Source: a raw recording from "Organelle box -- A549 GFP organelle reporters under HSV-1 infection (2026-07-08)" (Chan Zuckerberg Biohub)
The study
Live A549 human lung adenocarcinoma cells, each well carrying one GFP-tagged organelle marker, are left uninfected or infected with mCherry-tagged herpes simplex virus 1 (HSV-1) at MOI 3, and imaged on a spinning-disk confocal every 3 h. The collection allows organelles to be compared with and without infection.

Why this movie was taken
It is one field of the uninfected control, well D2, one of 18 control fields (wells A2, D2) beside 32 infected fields (B2, C2) with this marker. It was not chosen for what it shows. Top left: GFP-TOMM20, mitochondrial outer membrane, as a maximum projection that may not span the whole cell depth. Top right: label-free phase, one plane. Bottom left: the virus's mCherry channel, one plane; no virus was added to this well. Bottom right: Hoechst (DNA), one plane. Seven frames, at 0, 3, 6, 9, 12, 15 and 18 h after virus was added to the infected wells; 0.351 µm per pixel. Contrast is fixed, with gamma 0.7 on fluorescence; the brightest parts can saturate. Bleaching, drift and focus are uncorrected. Cells can move, divide or detach unseen between frames.

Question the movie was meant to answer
Without virus, what do the mitochondrial marker, the nuclei and the cell layer do over 18 h, as a baseline for the infected wells?

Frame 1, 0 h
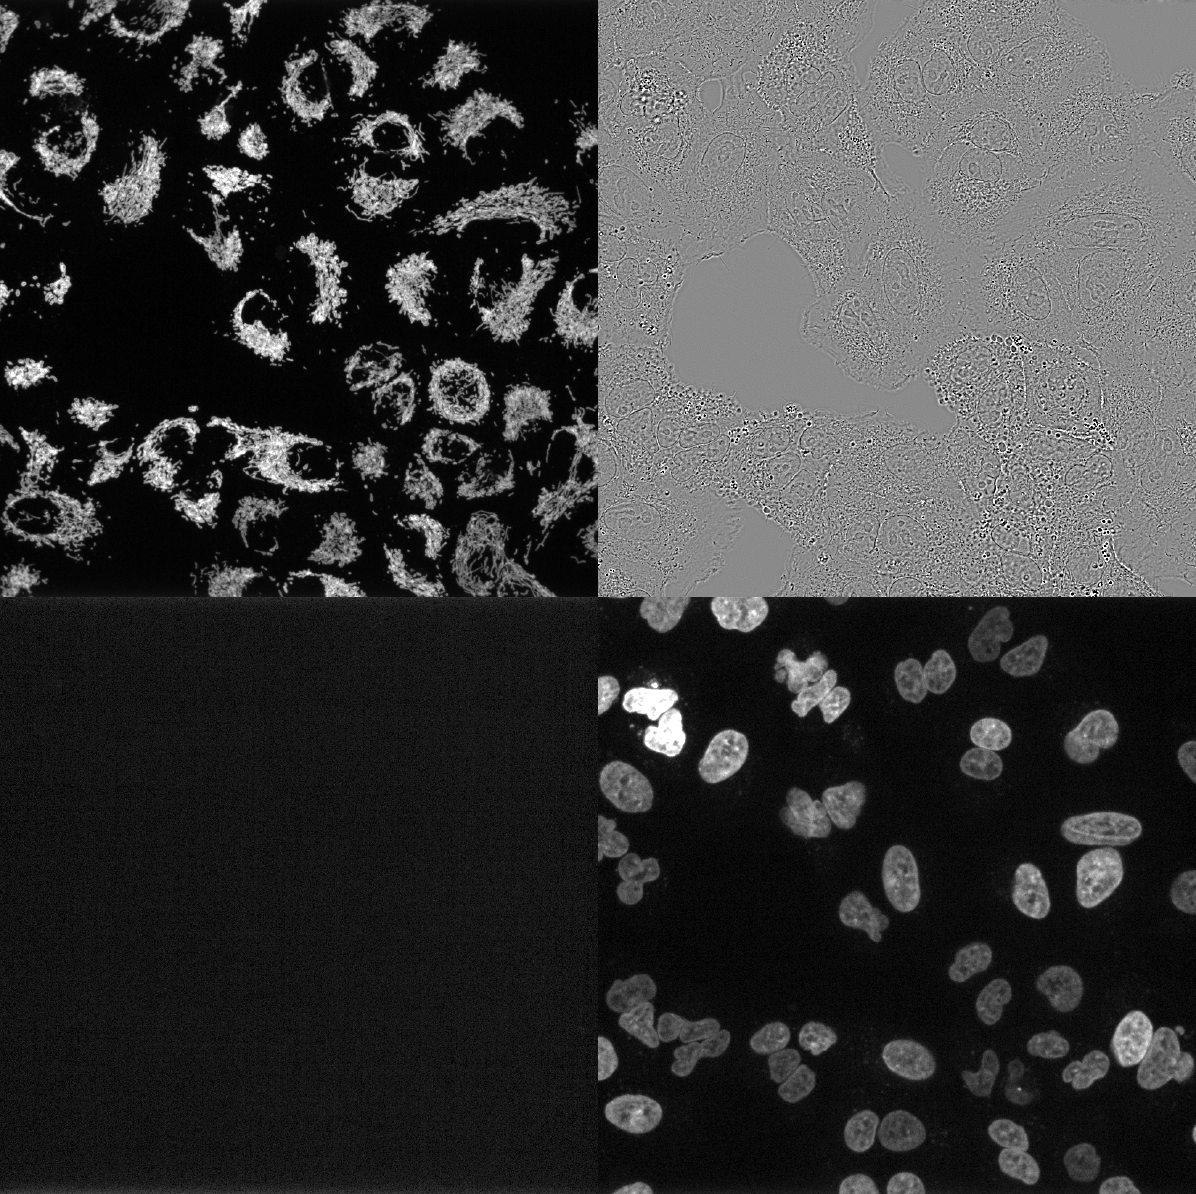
These A549 cells are lung epithelial tumour cells that spread, crawl and divide as a flat sheet. GFP-TOMM20, a receptor of the complex that imports proteins into mitochondria, marks the organelle's outer membrane, so it reports mitochondrial shape and position but not respiration or membrane potential. In mammalian cells generally, fusion and fission set mitochondrial length, while motors on microtubules set their position. In other work HSV-1 disturbs both mitochondria and nuclei; this well shows what the cells do without it, and the empty virus channel fits that.

At the start the layer is well spread but incomplete, with thin cell margins bordering a large cell-free gap. Most cells gather their mitochondria beside the nucleus, often as a one-sided crescent, probably around the microtubule-organising centre, with only scattered short pieces reaching the periphery. Network form already varies: many cells hold dense, short rods, one near the lower edge has long, winding filaments, and another rings its nucleus. Nuclei are mostly smooth ovals with textured chromatin, but several are lobed or tightly clustered, so irregular nuclei exist here without virus. I see no clear mitotic figure. One strongly Hoechst-bright pair lies in a granular cell that may be stressed or have more DNA or dye; one frame cannot decide.

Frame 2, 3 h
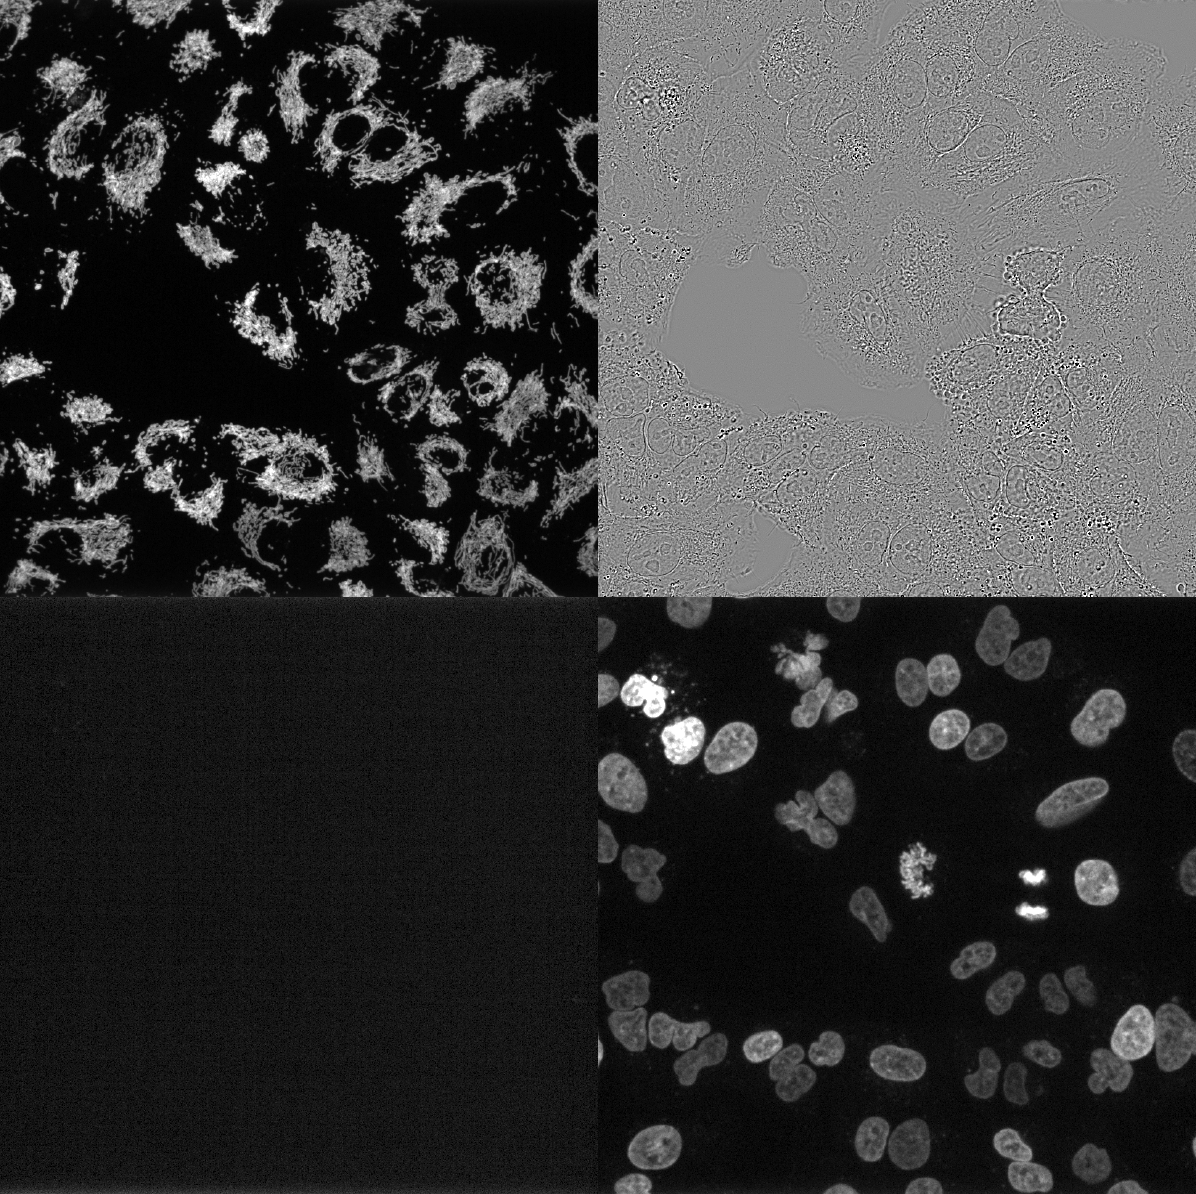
The uninfected cells are cycling. Beside the gap, one cell that had a smooth oval nucleus at 0 h now has condensed chromosomes in a ragged arc, probably prometaphase, although it is still fairly spread; the short mitochondria of its compact crescent have loosened apart. In other dividing cells, CDK1–cyclin B activates Drp1-driven fission (PMC7998912, PMC7429963). That may contribute here, but these pieces were already short before mitosis, so the visible change is dispersal. Further from the gap, a neighbour has gone from interphase to late anaphase or telophase: two compact chromatin plates lie in a pinched, blebbing cell, and mitochondria occupy both halves and the constriction, so each daughter should inherit some. The cell whose mitochondria ringed its nucleus has probably divided unseen, because two small, dim nuclei now lie there.

Interphase mitochondria rearrange but stay perinuclear rods and filaments. The gap's upper margin has crept inward slightly. The Hoechst-bright pair has separated amid bright specks, perhaps DNA fragments from a damaged cell, so abnormal nuclei also occur without virus.

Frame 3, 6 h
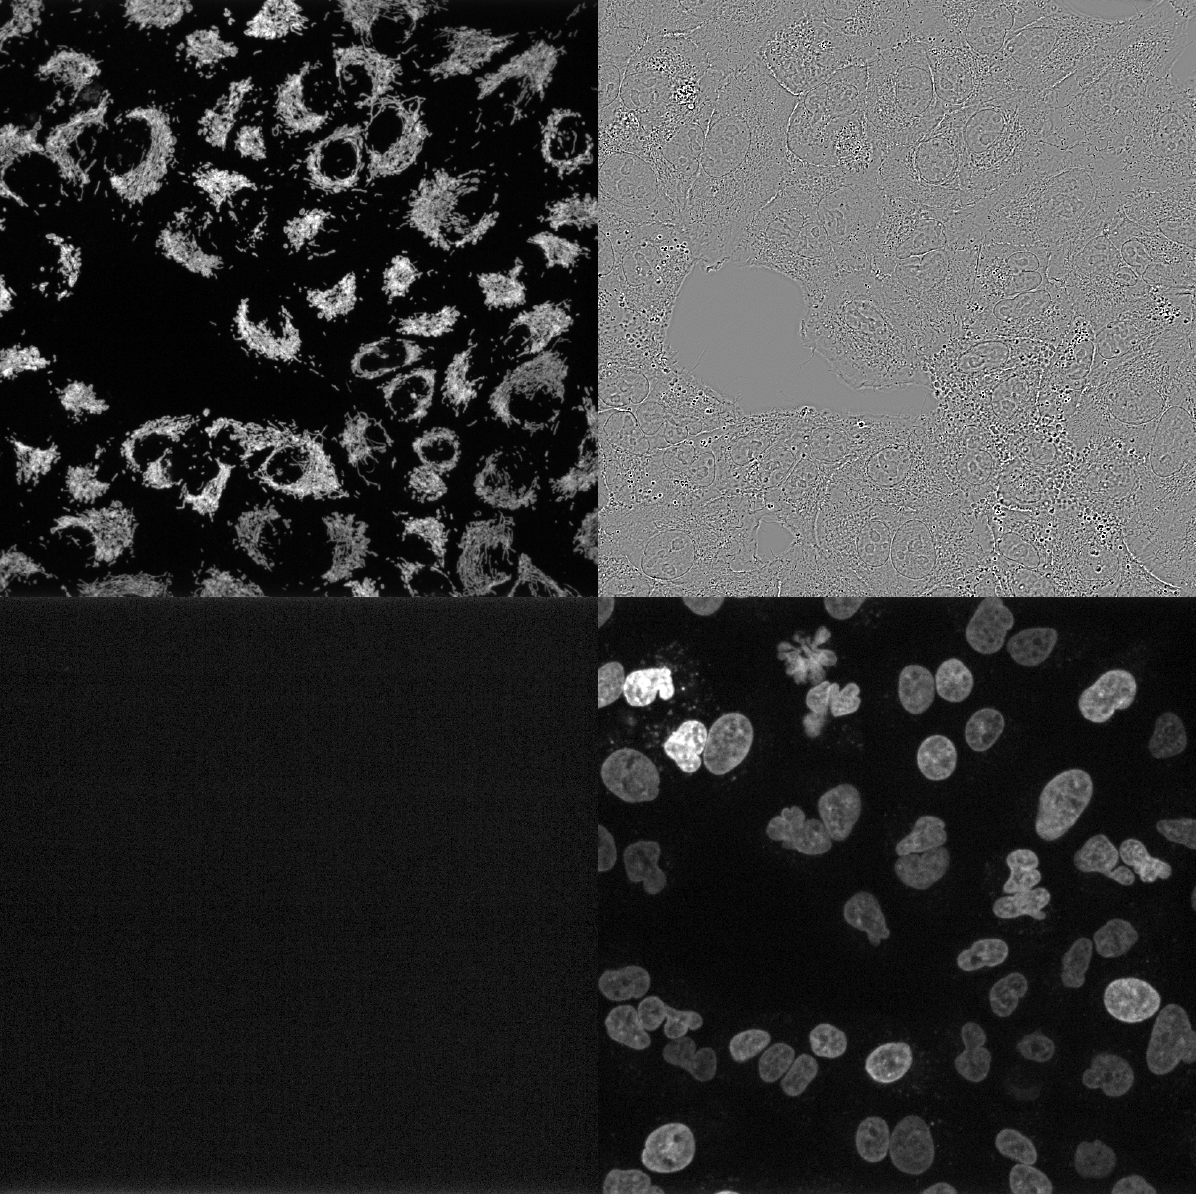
Both divisions caught at 3 h have finished, so these uninfected cells complete mitosis within the interval. Where the prometaphase chromosomes lay, two nuclei now press together, and compact mitochondrial masses lie mostly on their far sides. The anaphase pair has decondensed into two lobed nuclei, each near its own mitochondrial cluster, and the pinched, blebbing cell has flattened back into the layer. Their neighbour with the round nucleus probably divided unseen: in its place are two lobed nuclei and a smaller Hoechst-positive lobe, possibly a micronucleus. Lobing may be temporary as envelopes reform, or reflect segregation errors common in tumour lines.

Daughter mitochondria are dense, short tangles, but crowding in the projection hides whether fusion has resumed. Other cells keep perinuclear rods, filaments and rings. Cells have spread into the gaps, most clearly the small lower and upper-corner ones, while the main gap closes slowly. The flower-shaped nucleus and Hoechst-bright pair persist, and no mitotic figure is clear now.

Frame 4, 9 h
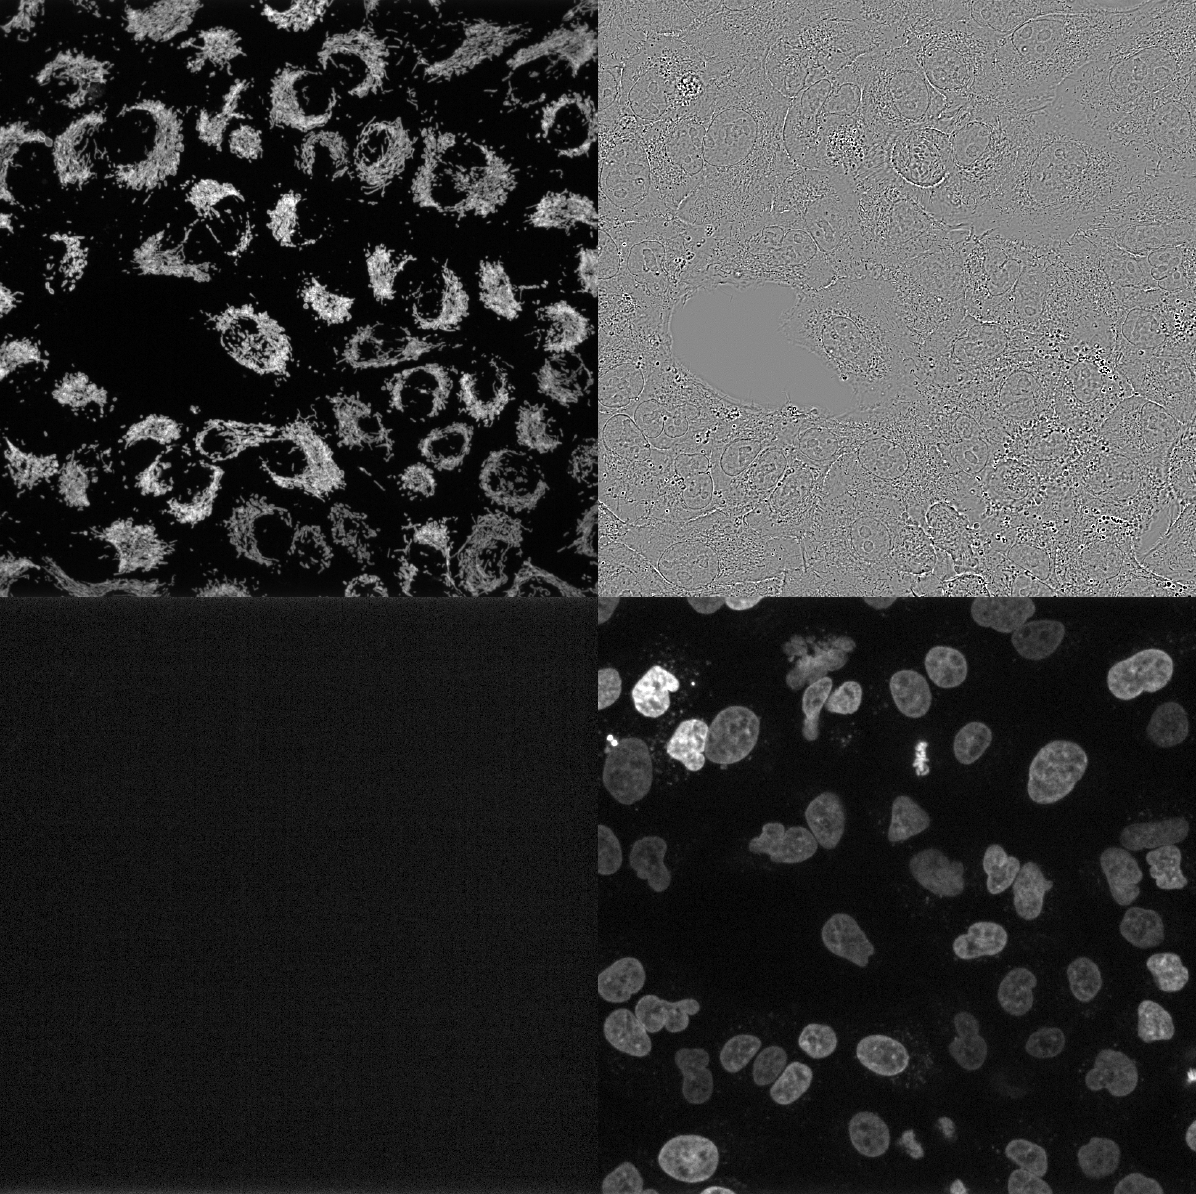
The uninfected layer keeps cycling and closing its gaps. The cell whose mitochondria ringed a round nucleus at 6 h has rounded up, and its chromosomes now form a tight metaphase plate flanked by loose, short mitochondria. Lower down, an interphase nucleus has become two compact chromatin masses in a pinched, blebbing cell in anaphase or telophase, with short mitochondria in both halves. Condensed chromatin in two cells cut off by the field's lower and right edges suggests further mitoses, so divisions are frequent in this interval. A large, bright nucleus on the gap's far side has given way to two smaller ones, probably an unseen division.

The earlier daughters are recovering: the pressed-together pair has separated, and the lobed pairs are partly smoother. The suspected micronucleus is no longer distinct, so some lobing was probably temporary envelope reassembly. Daughter mitochondria are spreading into crescents.

Most of the main gap's narrow arm and the small lower gap have filled, probably by lamellipodial spreading and crawling. The cell bordering that arm now has mitochondria around and over its nucleus, which suggests reshaping as it spreads.

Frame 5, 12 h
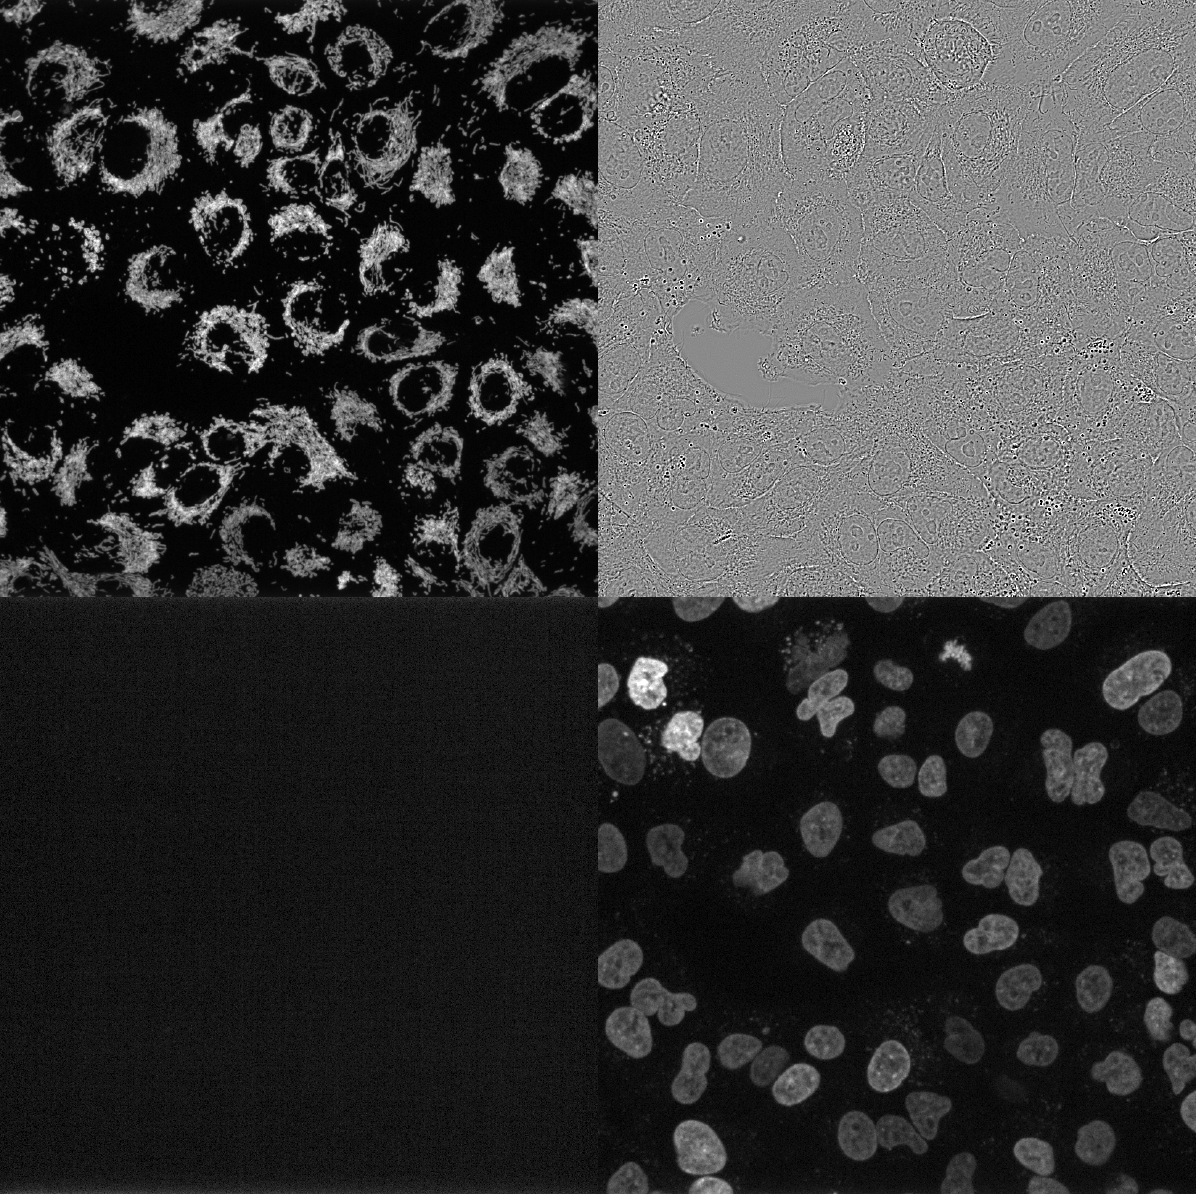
The uninfected cells keep dividing. The 9 h metaphase cell has divided, most likely into two of the small nuclei now clustered there, and the pinched anaphase cell has re-formed two lobed nuclei, each near its own compact mitochondrial mass. On the gap's far side, a large interphase nucleus has given way to two long, lobed ones. Its encircling mitochondria now form clusters on opposite outer sides, so this division probably ran entirely between frames. Near the upper edge, another cell has rounded up with condensed, ragged chromosomes, probably in prometaphase, and its mitochondrial crescent has become a ring around them.

Most interphase mitochondria keep their form: cells around the gap, including the one bordering it, still hold short rods. One cell at the gap's other margin is different. Its mitochondria are sparse and scattered, and some are round with hollow centres, perhaps swollen or doughnut-shaped. Such pieces were already present there in earlier frames, so this looks like one unusual cell and not a change across the layer. The cause is unknown, but rounding alone would not identify infection.

The main gap has about halved in area since 9 h as its bordering cell pushes a protrusion into it. The flower-shaped nucleus has lost its clear lobes and lies among Hoechst specks, possibly deteriorating.

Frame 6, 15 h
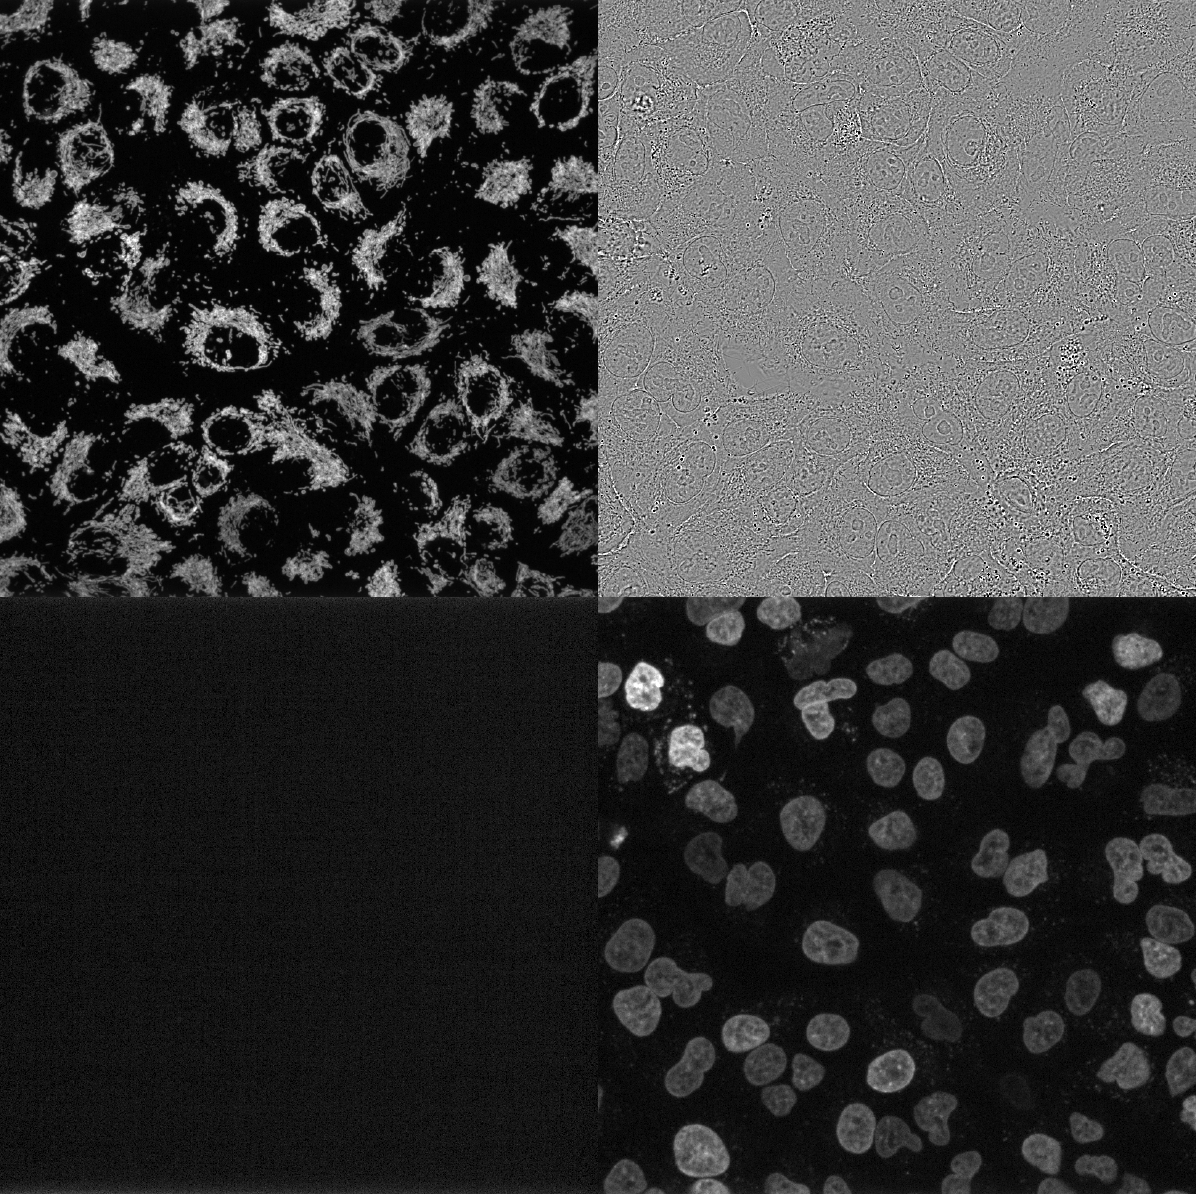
The uninfected cells keep multiplying even as the gap nearly closes to a remnant of roughly 100 µm², so contact has not yet stopped the cycle. The 12 h prometaphase cell has produced two smooth nuclei, each encircled by its own mitochondria. At least four other interphase nuclei, including the largest one near the Hoechst-bright pair, have each been replaced by two smaller nuclei with separate mitochondrial masses, probably divisions completed between frames. At the left edge, a compact, bright chromatin mass lies in a cell with a rough, blebbing outline and loosened mitochondria around it, so this cell is probably in mitosis, although the field's edge cuts it off and hides the stage.

Lobing has increased in the daughters across the gap: one now has a side lobe and the other is branched. Poor envelope reassembly or missegregation may therefore outlast mitosis, so lobing is not always temporary.

Interphase mitochondria remain mostly short perinuclear rods. Those of the gap-bordering cell now encircle its nucleus, while the cell with sparse, hollow, rounded organelles still keeps them. The flower-shaped nucleus's remnant persists, dim and speckled.

